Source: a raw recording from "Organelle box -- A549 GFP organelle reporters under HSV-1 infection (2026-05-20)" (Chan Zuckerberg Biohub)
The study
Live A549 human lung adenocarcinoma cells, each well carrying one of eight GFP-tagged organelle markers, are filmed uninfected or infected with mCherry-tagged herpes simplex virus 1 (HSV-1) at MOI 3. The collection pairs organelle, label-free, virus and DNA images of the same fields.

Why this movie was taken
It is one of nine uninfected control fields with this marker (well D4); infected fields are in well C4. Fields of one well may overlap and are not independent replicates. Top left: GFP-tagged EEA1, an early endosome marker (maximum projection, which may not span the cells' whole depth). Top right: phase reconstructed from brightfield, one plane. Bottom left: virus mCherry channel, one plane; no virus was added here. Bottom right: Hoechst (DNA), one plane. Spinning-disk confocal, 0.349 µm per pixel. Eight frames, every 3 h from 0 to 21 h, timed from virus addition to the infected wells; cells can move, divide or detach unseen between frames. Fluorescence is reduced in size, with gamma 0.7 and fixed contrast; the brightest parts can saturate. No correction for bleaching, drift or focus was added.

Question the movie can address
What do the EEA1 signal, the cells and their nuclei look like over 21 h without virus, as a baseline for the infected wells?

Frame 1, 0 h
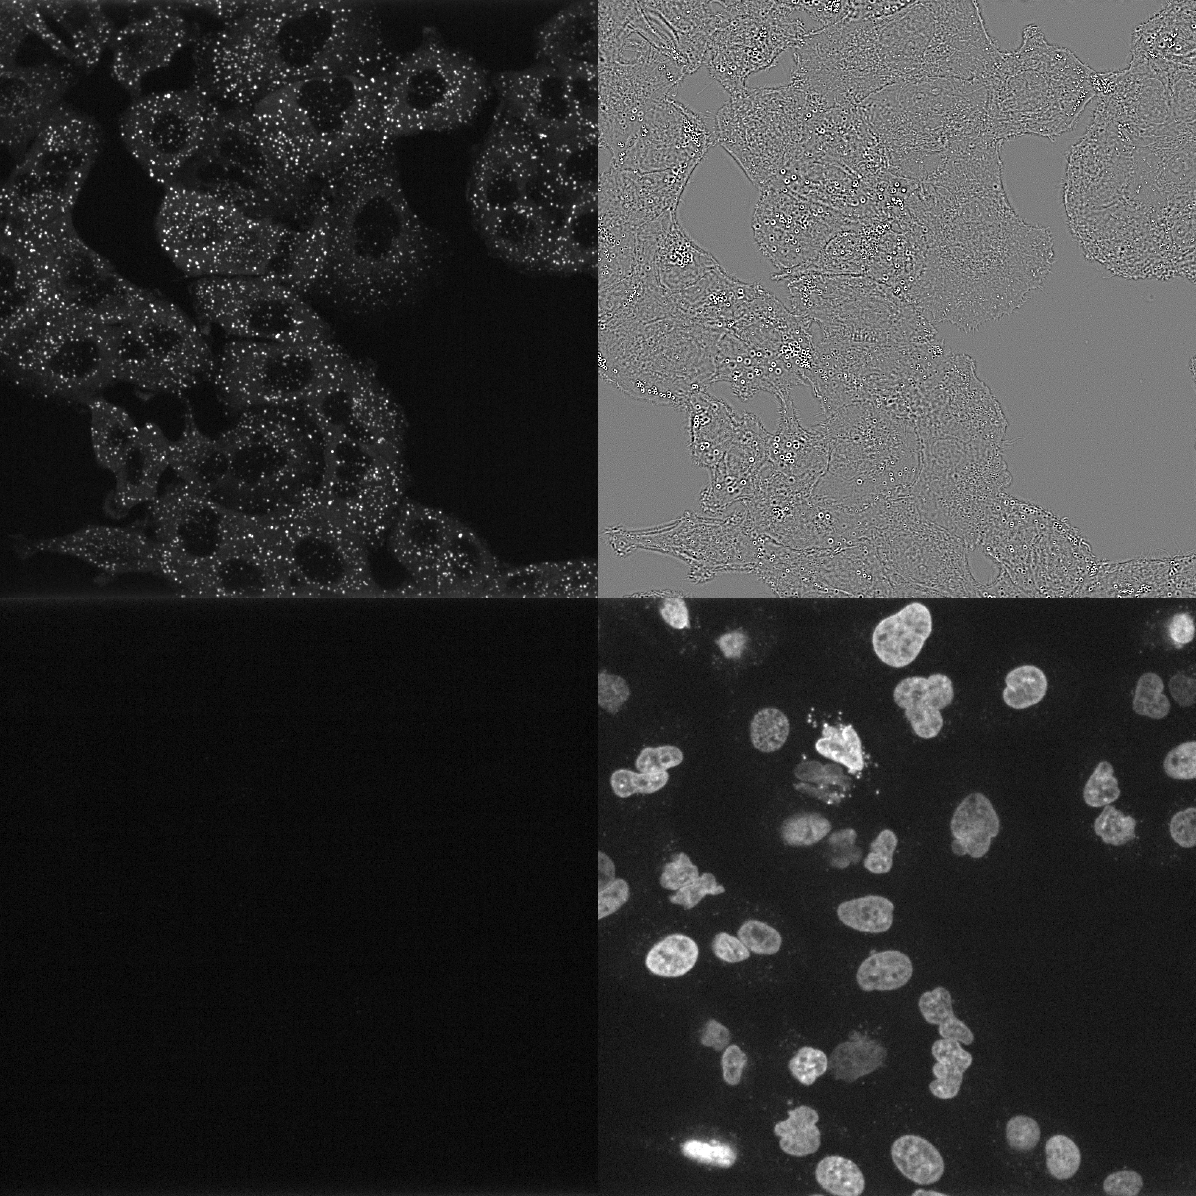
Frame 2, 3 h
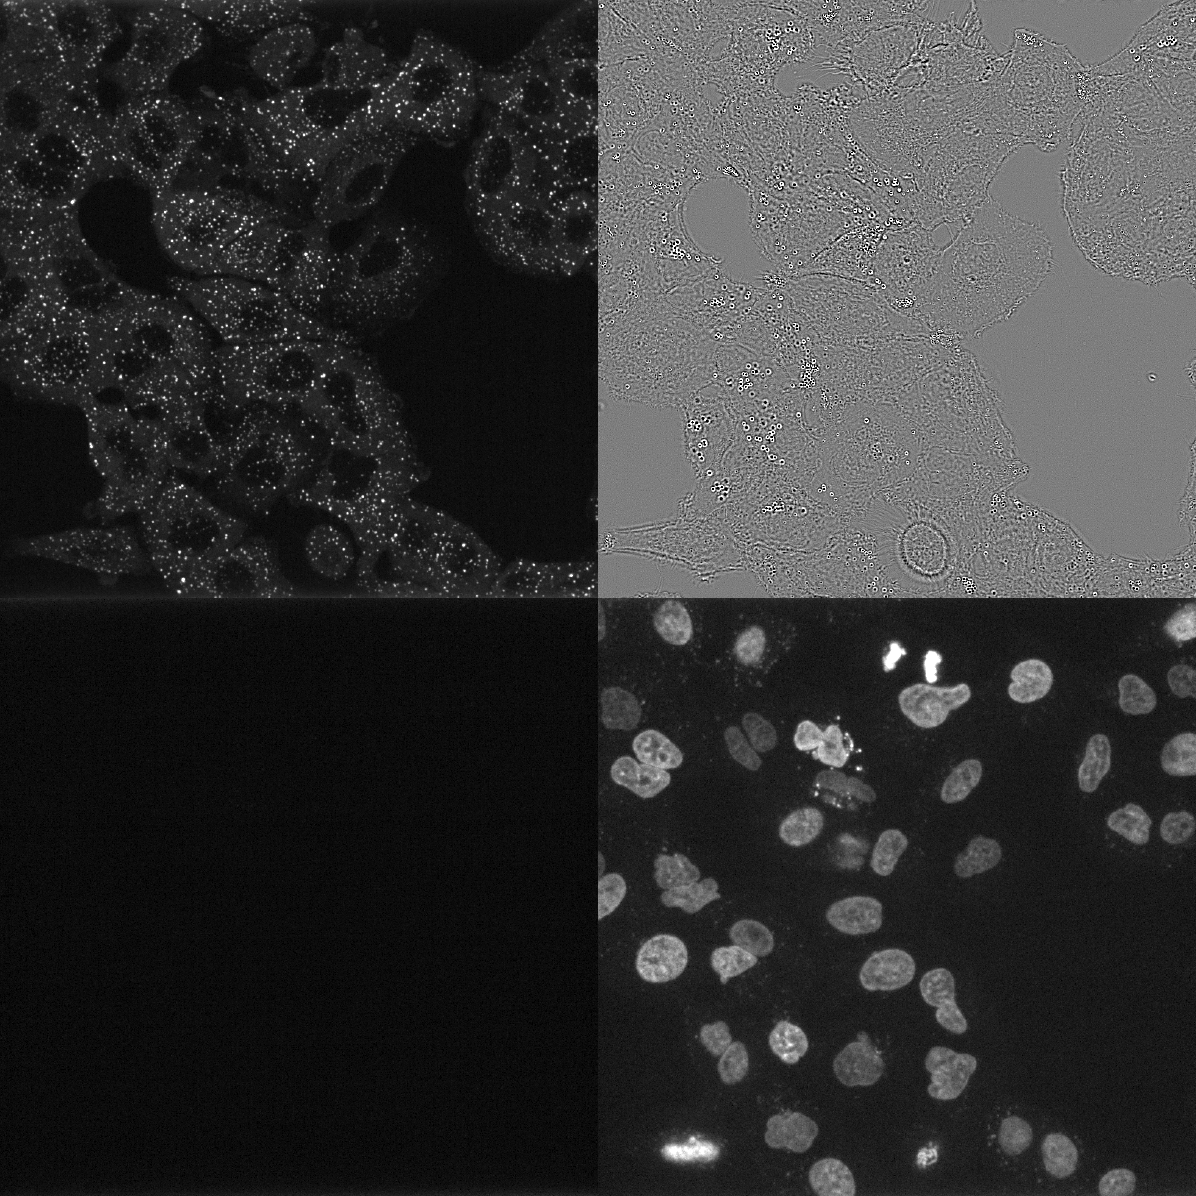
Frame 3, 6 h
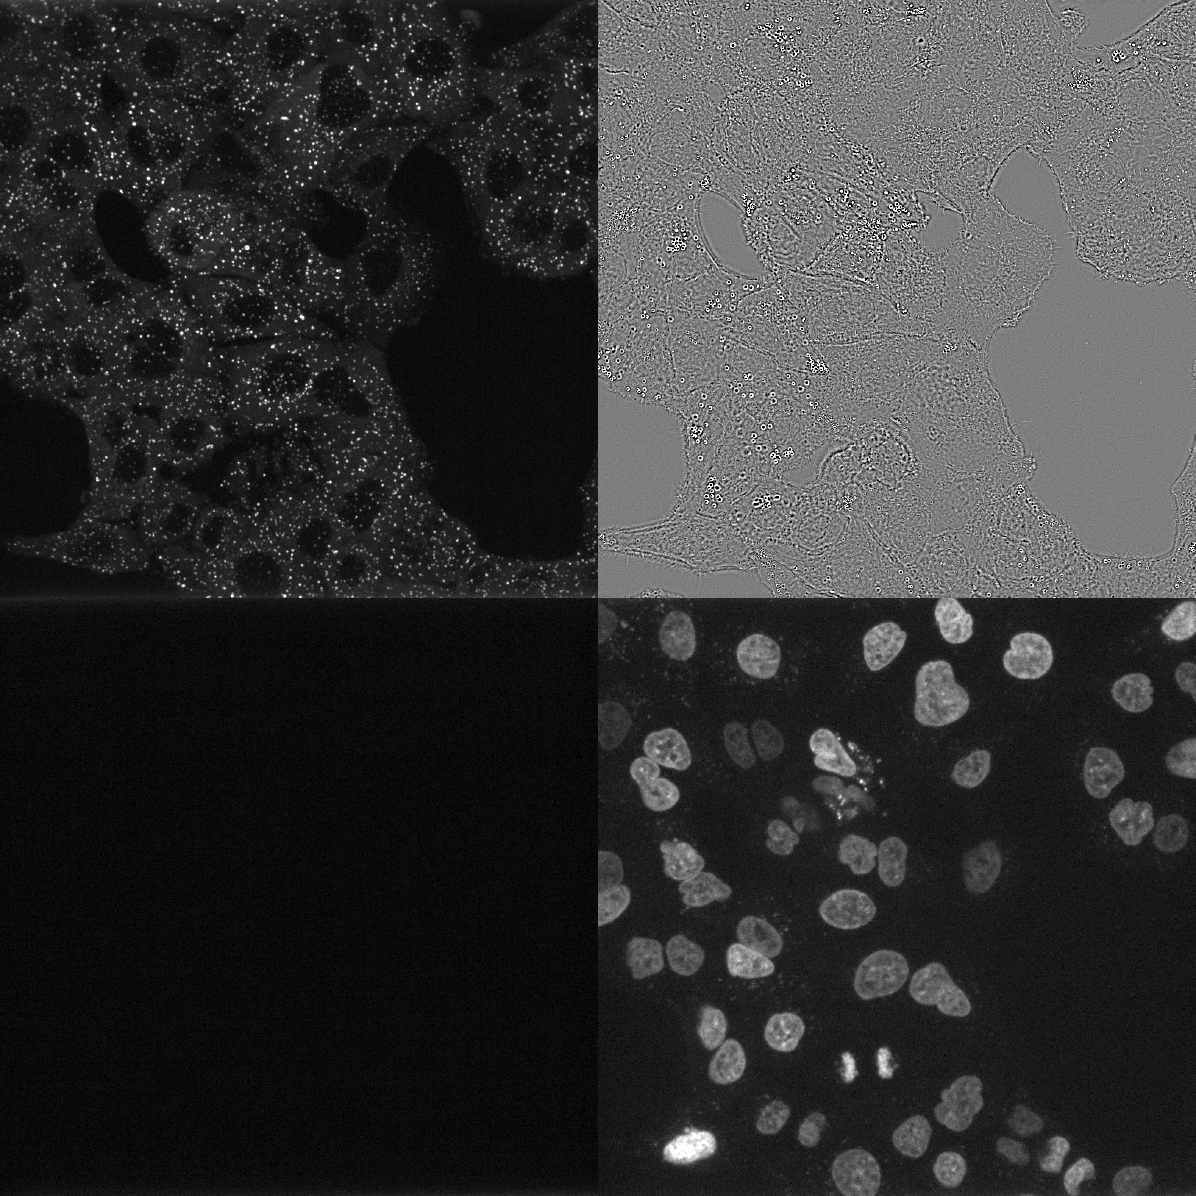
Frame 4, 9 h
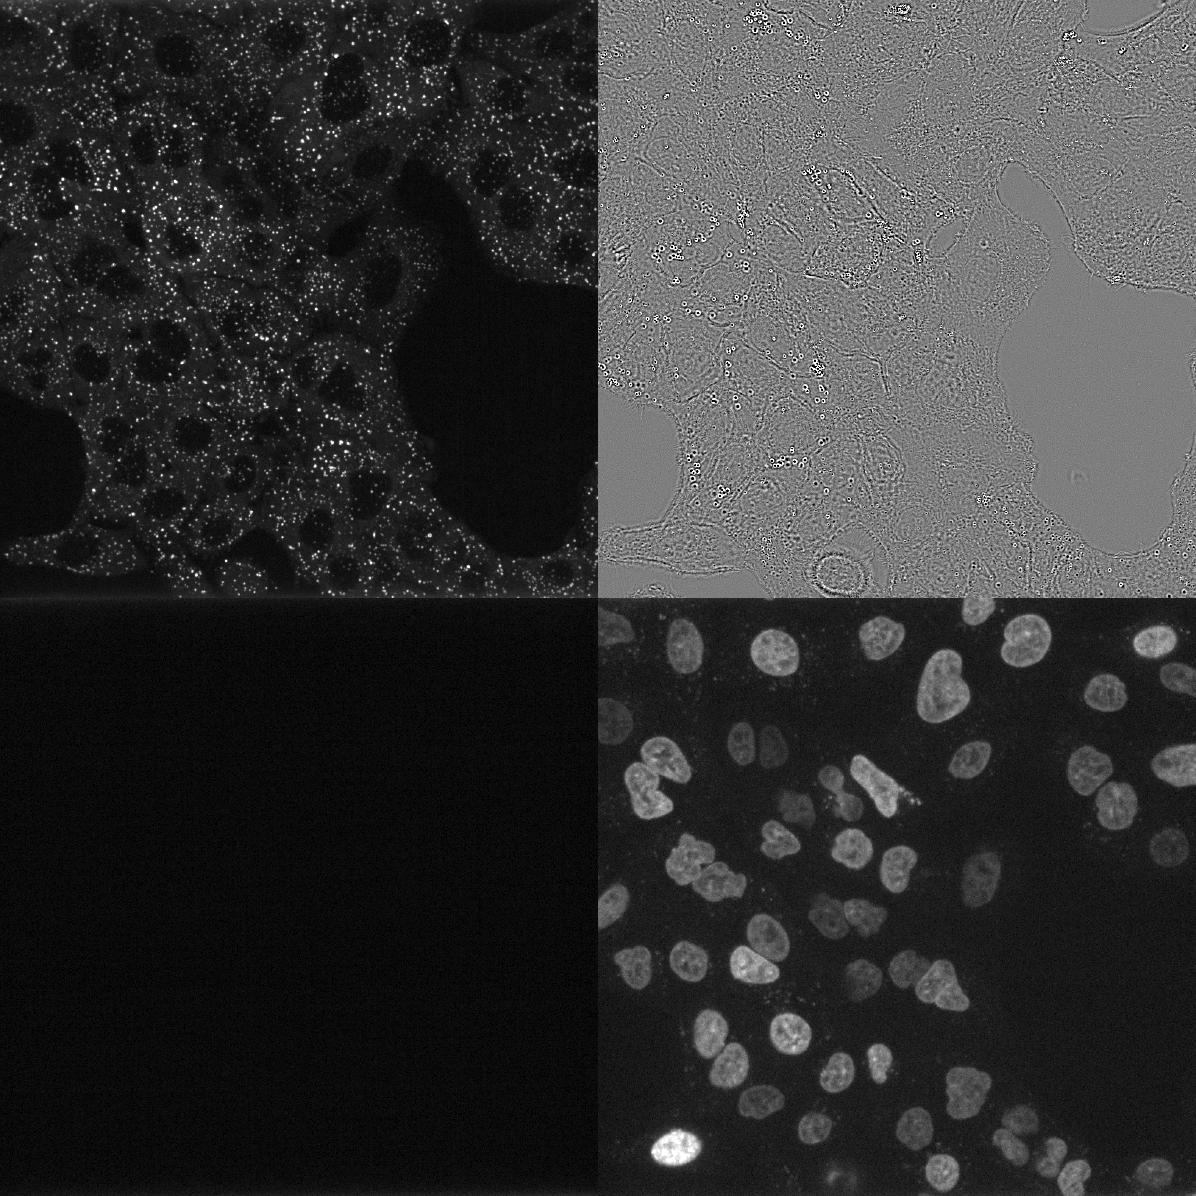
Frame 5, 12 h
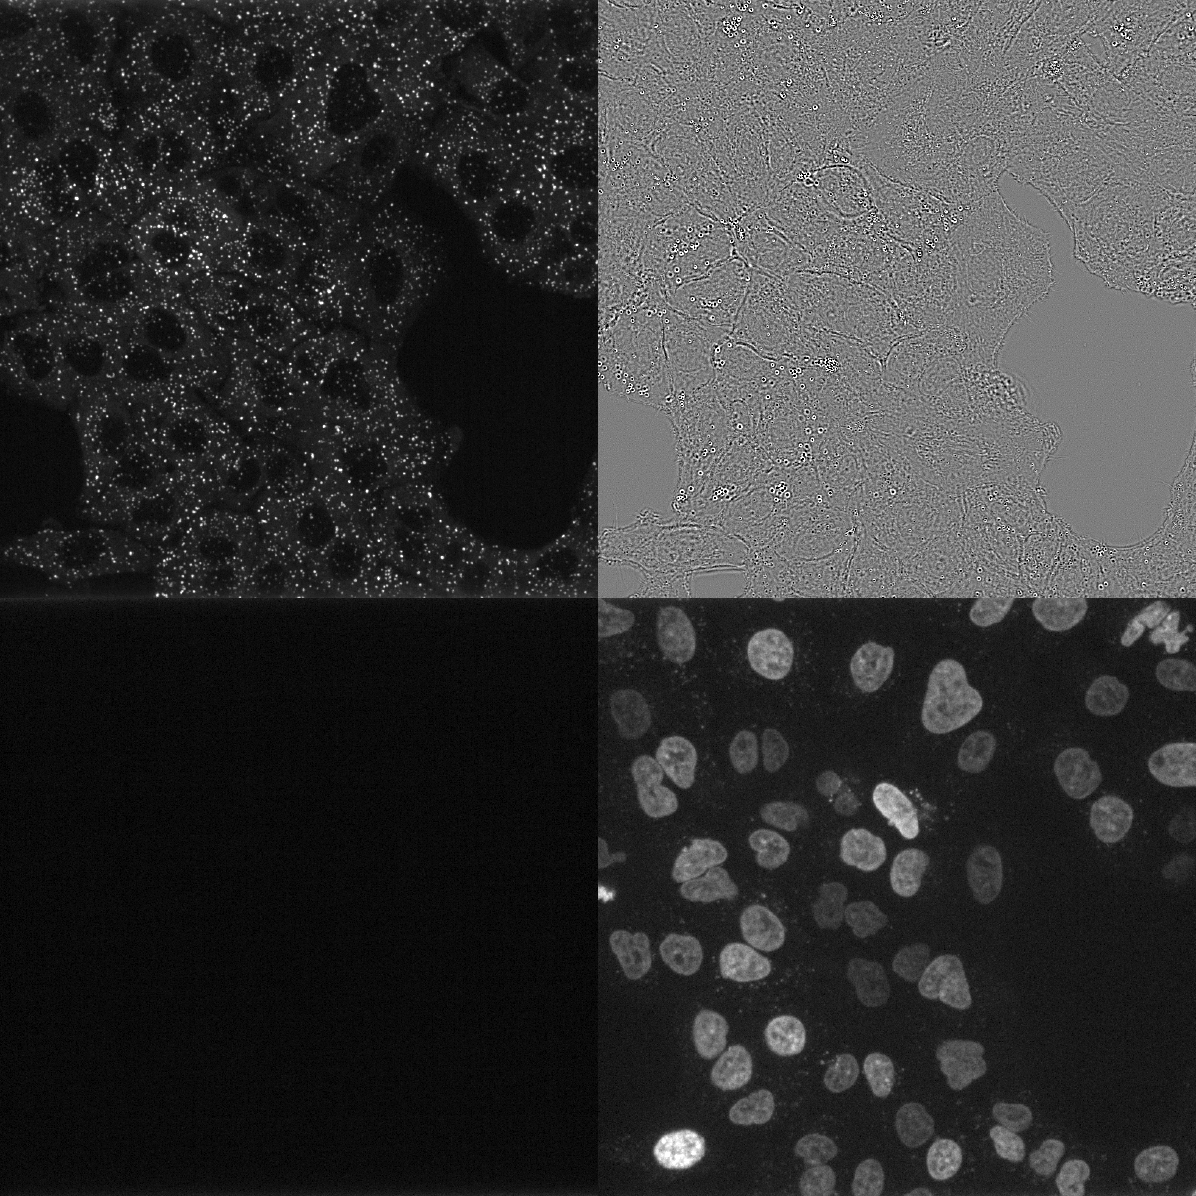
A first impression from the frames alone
Hoechst-positive specks and a bright nucleus persist in one apparent lineage, through a probable division. Seen: specks surround one bright nucleus at 0-6 h, are fewer at 9-12 h, and lie beside two bright nuclei at 18-21 h. The notes measure the pair's combined Hoechst as about equal to the earlier single nucleus. Inference: the cell probably divided at about 15 h and both daughters kept bright nuclei and specks, which argues against death debris. Possible causes are dye trapped in acidic lysosomes in a cell with high dye uptake or weak efflux, cytoplasmic DNA or micronuclei, or intracellular microbes. As a virus-free feature, it could be mistaken for cytopathic effect or for cytoplasmic viral DNA.

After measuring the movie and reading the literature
Cytoplasmic specks remain after one apparent cell division
In uninfected lung cancer cells, small dots that glow in the DNA-dye channel lie beside roughly half of the nuclei, and in one followed cell they are seen both before and after an apparent division; what the dots are was not tested.

What these specks are cannot be tested here: there is no lysosome marker in this well, no anti-DNA stain, no unstained control and no microbe test. What can be tested is whether they are real, whether they belong to one lineage, and whether that cell divided.

They are real. In the four control fields, 63 of 124 nuclear objects at 0 h and 112 of 193 at 21 h have at least three strong specks nearby; the negative-peak control gives 1 and 2. Both infected fields opened show them at 0 h (16 of 32, 12 of 23), so they do not require time in culture with virus. Gamma 0.7 makes faint specks look stronger, and Hoechst is one plane, so counts depend on focus; neither would create the specks. Hoechst is not projected or averaged over time. GFP leakage is excluded by a test that detects an artificial 5% leak.

They do not mark one lineage. A dim nucleus beside the bright one also carries specks, as do roughly half of all nuclear objects. Nuclear brightness mostly predicts speck number poorly. In D4_2 a bright nucleus keeps specks in 8 of 8 frames without dividing.

The division is likely, as 1 event. The single bright nucleus of 12 h is gone at 15 h, replaced by two compact clusters 10 µm apart within an elongated body in phase, and two bright nuclei follow at 18 h. The nearest other bright nucleus at 15 h is 63 px away and appears in metaphase at 18 h; the largest matched step is 43 px. A second, weaker case is in D4_8, where a binucleate cell is possible. I did not census all divisions.

Several measurements go against the first account. The pair's total dye is 1.43 times the 12 h parent, not equal. Speck counts near the bright nucleus at 0-9 h barely exceed the control, so early specks there rest on inspection. Counts rise after division and field-wide, which simple sharing of a fixed store does not predict.

Vesicles holding dye or autofluorescent material, probably lysosomes, remain the best inference at about 60%. Cytoplasmic DNA is next; the nearest paper opened gives that reading for similar spots in MDA-MB-231 cells (PMC12270630). What is left as new is a before-and-after view of one apparent division. The useful part is a caution: in this dataset cytoplasmic Hoechst specks occur without virus and alone should not be scored as viral DNA or damage.

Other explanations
1. Cytoplasmic DNA, micronuclei or mitochondrial nucleoids (about 17%). For: a DNA dye; the nearest paper attributes similar spots to cytoplasmic DNA. Against: micronuclei would be few and larger; nucleoids would be spread through the cell. Not tested.

2. Autofluorescent granules, not dye (about 12%). No unstained control. Mean mCherry-channel contrast at specks is 0.15-0.39 grey levels, so no strong red emission.

3. Mycoplasma or other microbes (about 6%). For: the rising number of specks over 21 h is compatible. Against: clustered beside nuclei and uneven between neighbours. Not tested.

4. Debris of a dead cell, on top or engulfed (about 4%). Against: the cell lives and apparently divides with specks beside it. Engulfed remains are not excluded.

5. GFP bleed-through (under 1%). Tested with a positive control: adding 5% of GFP artificially raises Hoechst contrast at the brightest EEA1 spots to 5.3-5.8 grey levels; the real value is -0.10 to 0.05 at 12 h (-0.14 to 0.24 over all times).

6. Two bright nuclei migrating in (about 5%). Needs a move of over 60 px in 3 h, against a largest matched step of 43 px.

7. Focus or chromatin texture: explains part of the changing counts, not the presence of specks.

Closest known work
Nearest, PMC12270630 (opened): Hoechst-stained MDA-MB-231 cells keep bright cytoplasmic spots after mycoplasma was removed; DNA staining alone is said to give false positives. Same: extranuclear Hoechst spots not due to microbes. Differs: other cell line, no time course or division; attributed to cytoplasmic DNA. Left as new: only that specks in A549 are seen before and after one apparent division.

PMC5113006 (opened): A549 cells vary in Hoechst staining through ABCG2, and single-cell-derived populations regain both states, which speaks against a fixed inherited dye level. Differs: flow cytometry, no specks.

PMC5590147 (opened): nintedanib, a weakly basic blue-fluorescing drug, collects in lysosomes of lung cancer cells. Same mechanism as proposed; not Hoechst.

PMC6163544 (opened): RAB5 endosomes cluster at spindle poles at mitotic onset; bears only on the two clusters at 15 h.

PMC8836802 (abstract only, not opened): unequal lysosome inheritance in human neural stem cells.

PMC11468280 (opened): long-term live Hoechst imaging; the words searched gave nothing on specks.

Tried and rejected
GFP bleed-through: rejected, with a positive control. Migration of two bright nuclei: matching argues against it. Overlap with EEA1 or phase granules at the site: nothing reliable; the same test finds a field-wide EEA1 excess (z 2.0-7.3), so the site test is underpowered. Nuclear brightness against speck number: mostly weak, inconsistent. Hoechst sums as DNA content: rejected for one slice, clipping, bleaching. Speck count close to the bright nucleus at 0-9 h: barely above the negative control, so not used as evidence. Whether the 15 h clusters are chromatin or gathered specks: cannot be told. No paper directly showing Hoechst in lysosomes found.

